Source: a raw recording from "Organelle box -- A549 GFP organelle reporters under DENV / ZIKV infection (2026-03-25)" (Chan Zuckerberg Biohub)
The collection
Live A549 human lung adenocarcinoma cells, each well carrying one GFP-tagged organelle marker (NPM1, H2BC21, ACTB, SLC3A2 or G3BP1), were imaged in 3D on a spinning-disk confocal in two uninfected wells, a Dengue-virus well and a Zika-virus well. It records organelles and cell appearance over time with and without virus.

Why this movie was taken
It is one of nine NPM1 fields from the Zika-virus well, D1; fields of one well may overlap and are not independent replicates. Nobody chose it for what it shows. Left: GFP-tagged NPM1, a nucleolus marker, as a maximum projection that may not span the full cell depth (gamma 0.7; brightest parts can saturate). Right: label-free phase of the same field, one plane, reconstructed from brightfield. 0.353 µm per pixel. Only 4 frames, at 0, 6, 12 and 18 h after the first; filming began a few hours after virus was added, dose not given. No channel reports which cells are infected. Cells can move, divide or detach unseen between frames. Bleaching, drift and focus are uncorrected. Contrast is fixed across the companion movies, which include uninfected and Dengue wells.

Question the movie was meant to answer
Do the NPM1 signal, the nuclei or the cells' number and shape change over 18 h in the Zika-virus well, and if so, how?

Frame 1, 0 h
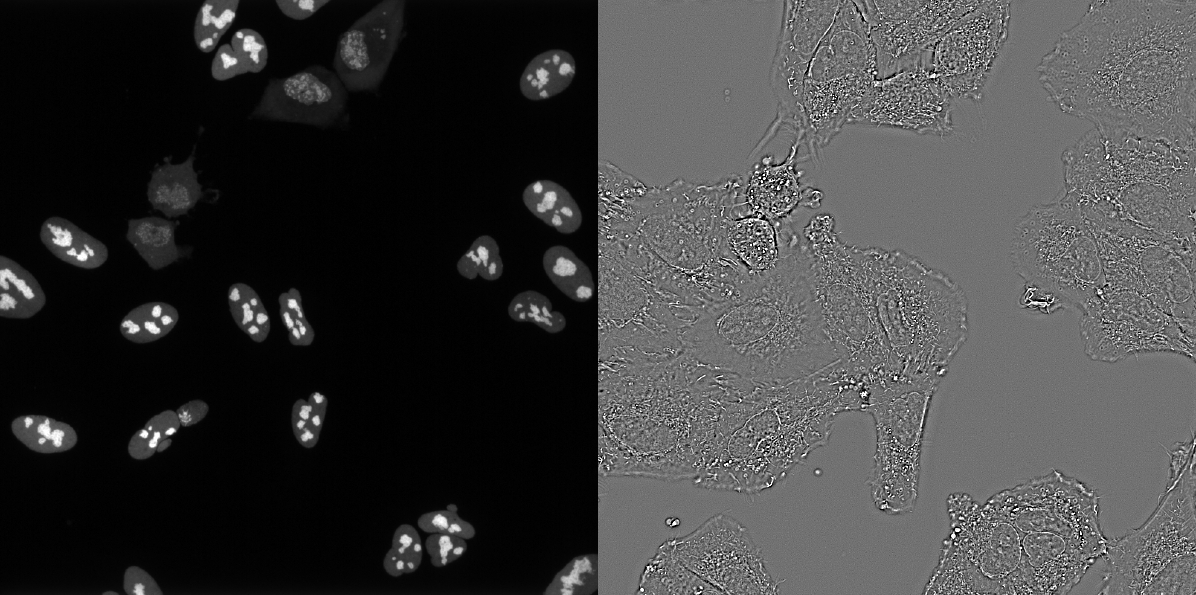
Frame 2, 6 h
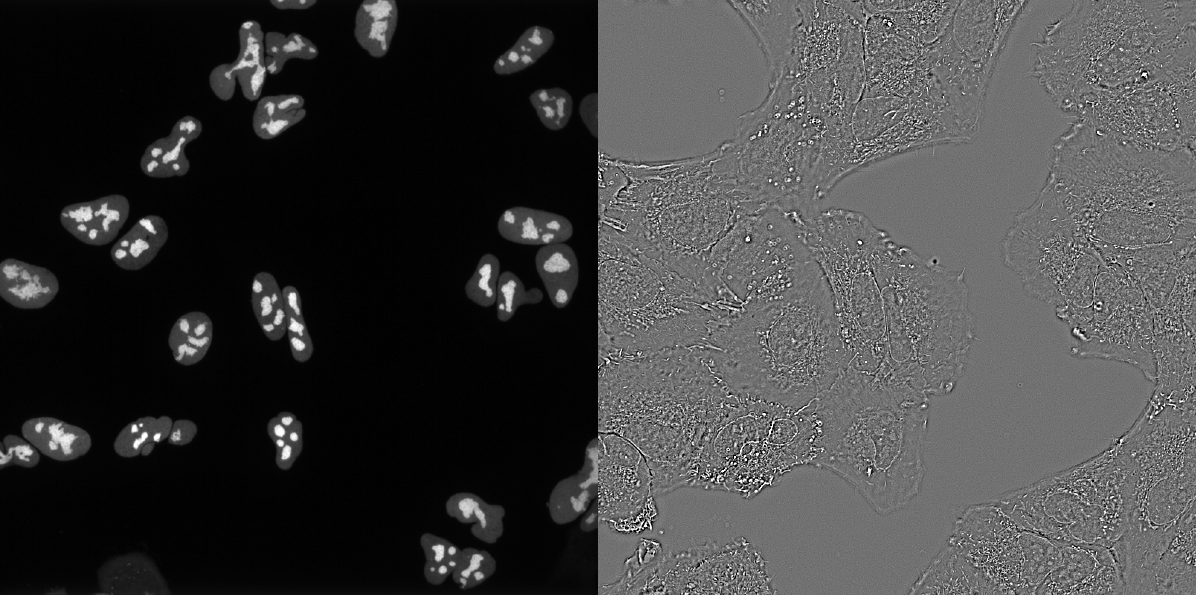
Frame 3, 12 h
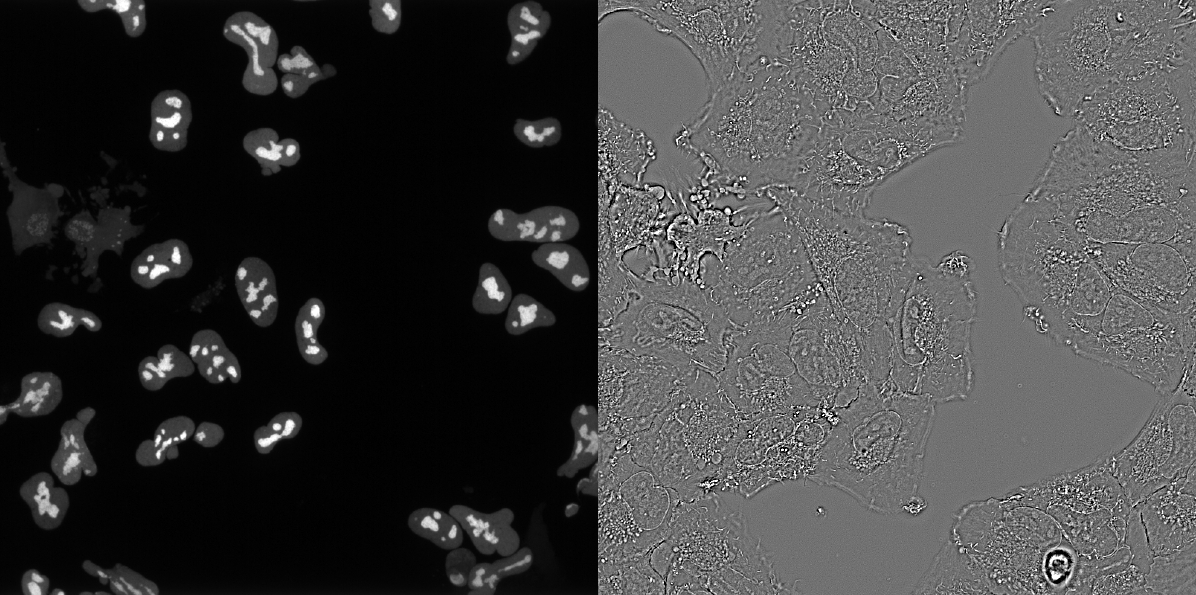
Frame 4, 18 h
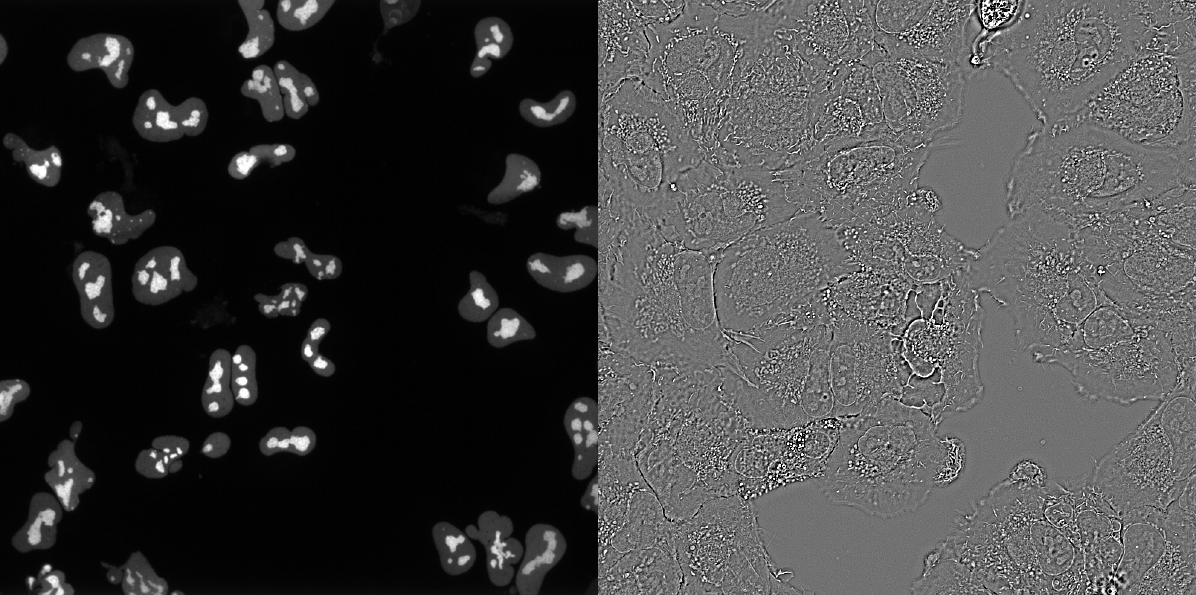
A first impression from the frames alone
Many nuclei become bean-shaped, hooked or lobed around granular cytoplasm while NPM1 stays nucleolar. Frames show: nuclei are mostly smooth ovals at 0 h, somewhat indented by 12 h, and commonly bent by 18 h. Many hollows face a densely granular patch beside the nucleus in phase, and NPM1 does not leak out. Earlier notes count strongly indented nuclei rising from 1 of 17 to 12 of 28, with few in uninfected fields. Known: Zika gathers ER into perinuclear replication compartments. Inference: an organelle mass or altered cytoskeletal pull deforms the nucleus before any visible nucleolar failure. Nuclear shape would then be an earlier label-free sign of infection than NPM1 redistribution. Infected cells are not marked, and only one Zika well was sampled.

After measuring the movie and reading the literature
Nuclei buckle into bean shapes in Zika well
After 18 hours in one Zika-treated well, 13 of 76 cell nuclei were bean- or hook-shaped against none of 40 in two uninfected fields, a distortion already described beside the membrane compartment that Zika virus builds next to the nucleus, while the marker NPM1 stayed largely in the nucleoli.

What cannot be tested comes first: nothing in these movies marks infection, ER or viral RNA, and there is one Zika well. The cause of the bending is therefore inferred.

The bending itself is real. In the Zika well nuclei are mostly smooth ovals at 0 h; by 18 h many are beans, hooks or crescents. Low solidity (<0.90) rises from 1/18 to 15/25 in the main field and from 5/48 to 33/76 over three Zika fields, but stays flat in two uninfected fields, 3/25 to 5/40. Leaving out the main field, it is 18/51. Dengue lies between, 8/31, and is not distinguishable from Zika (p=0.12), so the effect is not shown to be Zika-specific.

Two shapes need separating. Lobed or blebbed nuclei are ordinary here and occur without virus (5/40). The single broad hollow is the distinguishing form: 13/76 Zika, 2/31 Dengue, 0/40 uninfected, from a shuffled but not fully blind gallery. Eight of the 13 are in the main field; the other two give 5/51, only borderline against 0/40, and one bean was present at 0 h. Crowding is unlikely: among nuclei with few neighbours, 24/51 Zika against 2/28 uninfected were indented. Time since division was not controlled. Projection cannot easily explain it, because bent outlines also show in single-plane phase.

Beside many hollows lies densely granular cytoplasm, sometimes with a rounded, finer body. Measured, the excess is small: 17/28 Zika hollows, ratio 1.14, p=0.04; 11/28 show none.

NPM1 stays largely nucleolar. Nucleolar fraction is 0.60 against 0.63 (p=0.03) and perinuclear signal 1.7% against 1.6% of nucleoplasm (p=0.045): slight shifts against a strict 'no change', of a size that separate wells might give. Neither tracks bending within the Zika well.

The likeliest cause (about 70%) is the virus's collapsed ER compartment denting the nucleus. This is published: PMC8699624 states that in Zika-infected SNB19 cells the nucleus is typically distorted into a concave bean-like shape adjacent to the viroplasm, which is mature in 79% of infected cells at 24 h and 23% at 12 h, with dengue later at 48 h. In A549, Zika replication vesicles are reported to cluster on one side of the nucleus (PMC13288479).

The proposal that shape is an earlier sign than NPM1 redistribution is not shown: NPM1 never clearly redistributes, and no infection status exists to test prediction. With no paper for the dataset, what remains is a live A549 observation, with uninfected fields for comparison, consistent with a known effect.

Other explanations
1. Ordinary lobing after mitosis or crowding (about 12% as main cause). For: lobed nuclei in uninfected fields at 0 and 18 h (5/40 at 18 h); time since division not matched. Against: uninfected low-solidity fraction did not rise (3/25 to 5/40); with 0-3 neighbours 24/51 Zika, 4/16 Dengue, 2/28 uninfected.
2. General stress, interferon or cytoskeletal pull without a viral mass (about 10%). For: 11/28 hollows without extra texture; Dengue partly alike. Against: rounded or granular bodies in hollows.
3. Well or batch difference (about 6%). For: one Zika well. Against: groups alike at 0 h (p=0.82); both uninfected wells low at 18 h (1/21 and 4/19).
4. Segmentation, touching nuclei or projection artefact (about 2%). Against: bent single nuclei are plain in GFP and in single-plane phase.

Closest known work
PMC8699624 (opened), the nearest: same bean-like concave nucleus beside the Zika viroplasm, with time course and slower dengue. Differs: SNB19 astrocytoma cells, mainly fixed ER/envelope staining (the text cites its Figure 1 and Movie S1 for this); I saw no nuclear-shape count against uninfected cells and no NPM1 readout in the passages read. Left as new: only live A549 counts and the NPM1 readout.
PMC13288479 (opened by keyword): A549, Zika and West Nile replication vesicles cluster on one side of the nucleus at the MTOC in a vimentin cage; none of my nuclear-shape keywords matched.
PMC10754076 (opened by keyword) and PMC13517270: perinuclear ER replication compartments; no nuclear-shape match.
PMC5915449 (opened by keyword): perinuclear Zika factory in Vero; no nuclear-shape match.
PMC10766649 (abstract only): SUN2 links nucleus and cytoskeleton in flavivirus replication.
PMC7354628 (abstract only): nucleoporins altered by Zika and Dengue.

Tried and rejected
- Nucleoplasmic NPM1 specks as a virus effect: the detector scored most nuclei in every group, uninfected included (Z 57/68, D 25/29, U 34/38 at 18 h), so it was not specific and was dropped (that script stopped before its statistics).
- Crowding as the cause: not supported in the neighbour-count strata, though cells are few.
- Two further decoded folders (other9, other10) were already on the disk; their statistics and contours were printed in checks before I noticed they were not among my five opened movies. Their identity was only guessed from numbering. They are excluded from all counts.
- Not examined: the other six Zika fields, the H2BC21 wells, per-cell division history, and sensitivity of the counts to the segmentation threshold.

